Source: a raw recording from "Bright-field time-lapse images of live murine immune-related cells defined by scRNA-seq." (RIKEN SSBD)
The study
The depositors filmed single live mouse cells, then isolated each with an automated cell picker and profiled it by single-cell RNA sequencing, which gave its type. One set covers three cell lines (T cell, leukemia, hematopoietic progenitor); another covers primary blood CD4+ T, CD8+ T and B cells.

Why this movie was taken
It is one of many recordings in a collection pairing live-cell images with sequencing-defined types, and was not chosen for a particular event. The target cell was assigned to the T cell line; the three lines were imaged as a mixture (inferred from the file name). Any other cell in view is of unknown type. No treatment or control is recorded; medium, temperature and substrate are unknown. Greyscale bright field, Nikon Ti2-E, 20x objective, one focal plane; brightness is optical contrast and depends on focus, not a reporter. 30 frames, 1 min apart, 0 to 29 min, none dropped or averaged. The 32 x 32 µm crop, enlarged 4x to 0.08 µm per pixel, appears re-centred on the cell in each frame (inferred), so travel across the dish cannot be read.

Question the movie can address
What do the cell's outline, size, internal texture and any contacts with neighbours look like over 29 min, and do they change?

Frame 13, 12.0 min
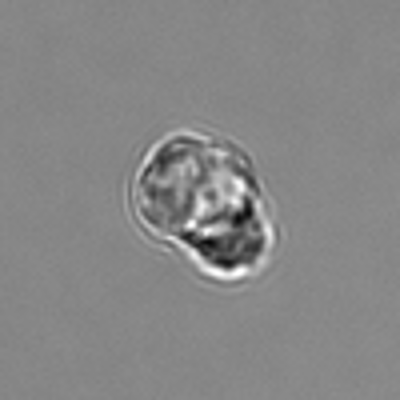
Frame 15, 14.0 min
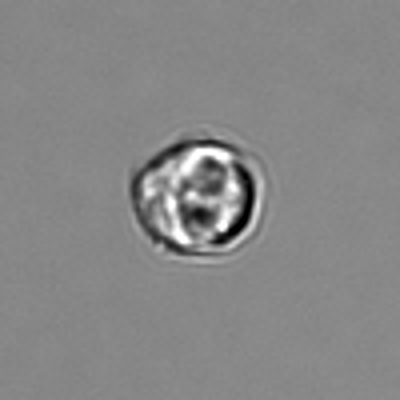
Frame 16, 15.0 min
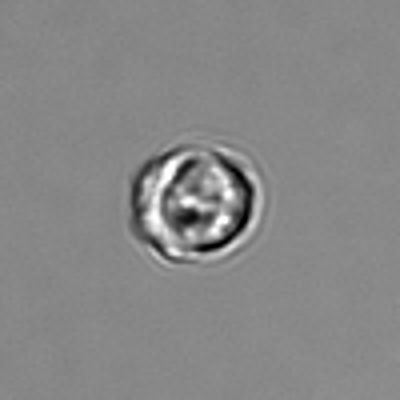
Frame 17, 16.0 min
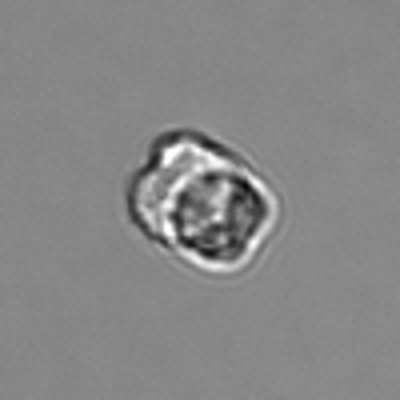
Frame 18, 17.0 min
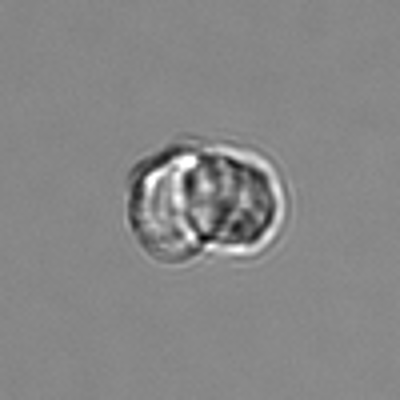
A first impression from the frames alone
The two lobes may exchange size: the haloed end, small at 12-13 min, may be the large end at 19-22 min. Seen: at 13 min the halo-free body is large and the haloed one, at the lower right, is small. The haloed body stays on the same side at 14-18 min, reaches about 7-8 µm by 16-17 min, and the haloed body on that side is the larger one at 19 min. A dark spot near its lower outer flank recurs at 17, 18 and 19 min and continues to 20-21 min, which links the body at 17 min to the larger one at 19 min. The other end then shrinks at 21-22 min and is gone by 25 min. Inference: this could be one slow, one-way transfer of contents through a ring from one lobe to the other, instead of rocking followed by a separate retraction. Established knowledge: lymphocytes can pass their contents and nucleus through a constriction ring while moving. Two separate cells should not exchange size. Against it, halo depends on height, the smaller body is the darker one both early and at 22 min, and the link across 14-16 min is weak.

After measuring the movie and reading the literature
Two-lobed cell's larger side switches, then rounds
In one movie, a small immune cell pinched into a big and a small lobe tips on end, reappears with the bigger lobe on the other side and rounds up; its contents may have flowed through the waist, but the cell simply turning over is nearly as likely.

Tests that failed or went against the transfer reading come first. No label marks the nucleus or cytoplasm, so flow through the waist cannot be tested directly. The dark spot proposed as a landmark cannot be followed from 17-18 min to 19-20 min. The smaller lobe is darker both before the tilt (6 of 6 frames) and after it (3 of 4), as expected if the same lobe had changed sides, although a small knob on another cell is also dark. The late size ratio is not new: the smaller lobe already held 0.35-0.36 of the volume at 4 and 6 min. The left lobe does not measurably shrink at 19-22 min.

What is seen, in one cell and one event (1 of 6 movies), is this. The larger lobe lies on the left for the first 12 min, with a left share of 0.75-0.82 at 10-11 min. The body tips steeply at 12-18 min. At 19-22 min the left share is 0.32-0.40. The waist then fades, and one rounded body remains whose volume (640 +/- 32 um3) matches both lobes together (605 +/- 23). This favours one cell over two. A single leukemia cell in the dataset gives the same ring-in-ring view when on end, so that view needs no second cell.

Two measurements favour contents moving from left to right with the sides kept. The haloed, differently focused side turns smoothly from -74 to +31 degrees across 13-19 min with no level frame, while the later tilt reversal does show level frames at 20-21 min. Rigid turning that leaves the left side raised before and after must pass through level. The right lobe also grows from 6.6 to 9.4 um, but frame 15 cannot be fitted sensibly and left-lobe fits are unstable. At 1-min sampling, a flip can be missed: the axis swung about 50 degrees between two frames.

The raw data could mislead in a single focal plane: projection foreshortens the tilted cell and halo loss shrinks its outline by about 1 um. That could contribute to the gradual diameter trend, but not to the reversed proportions in the near-level frames 21-22. No frames were averaged or dropped; each crop is re-centred, so position is not used.

I put transfer at about 0.5 and turning over at about 0.4. None of 5 other movies repeats the event, and this cell is unusually small. The nearest paper opened, on stable-bleb cells, already describes belt-like constriction in non-adherent cells. At most this is one unproven new example.

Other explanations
1. End-over-end turning of one two-lobed cell plus ordinary fluctuation of the waist: about 0.4. For: steep tilt at frames 13-19; smaller lobe darker before and after; late ratio already seen at frames 5 and 7; axis swings about 50 deg between frames 12 and 13, so a fast flip can fall between frames. Against: no level frame at 14-20, steady haloed side, gradual right-lobe growth.
2. Two cells, fusion, a regressing division furrow, or one cell inside another: about 0.07. For: ring-in-ring views; fusion and furrow regression also conserve volume and are not excluded by shape. Against: a single leukemia cell gives the same views; smaller lobe only 100-230 um3 against about 1,580-2,290 um3 for other T-line cells; no inner boundary at frames 27-30.
3. Focus or segmentation artefact alone: about 0.03. Outline shrinks by about 1 um when halo is lost and contributes to the diameter series, but the reversed proportions persist in near-level, fully haloed frames 21-22.
Compatible with 1 or the main reading: a shrunken or stressed cell with contractile blebbing; this cell has about 40% of the volume of two other T-line cells and about 28% of the third.

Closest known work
Nearest opened: PMC4328143 (passages), stable-bleb zebrafish progenitors. Same: non-adherent single cell, belt-like cortical constriction, pear shape, reversible. Differs: stable polarity, no change of the larger side, not a T cell line.
PMC12148041 (opened, passages): Drosophila fat body cells swim by actomyosin waves travelling rearward, elongating or rounding; it cites T lymphocyte swimming with only minor deformation. Differs: cell type; no two-lobed exchange in the passages read.
PMC8982894 (opened, passages): periodic contraction waves in mouse blastomeres; less close.
Abstract only: PMC3305346 (curvature waves in Dictyostelium), PMC12849310 (cortical flow in detached Dictyostelium).
PMC7499394 (lymphocyte swimming): not in the open collection.
From memory, untested leads: shape oscillations of suspended fibroblasts and fragments, furrow oscillations in cytokinesis, classical lymphocyte constriction rings.
Left as new: at most one label-free example, in one T-line cell, of the larger lobe changing side before rounding, and only if turning over is excluded.

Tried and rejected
Dark-spot tracking: coarse detector missed the visible spot at frame 20, so its null does not count; fine detector finds it at 20-21 but cannot link it to 18-19. Automatic waist search misplaced the cut in some frames (for example 10 and 23) and found none at 9; hand-placed notches were used for the main comparison. Inscribed disc: inconclusive from halo loss. Frame 15 circle fit discarded as degenerate, though taken literally it would be a side swap. Lobe darkness as identity: points to turning over, but is confounded with lobe size. The pair lies off centre at frames 20-21 (centroid x 165-167), probably crop re-centring on one lobe; not used as motion.

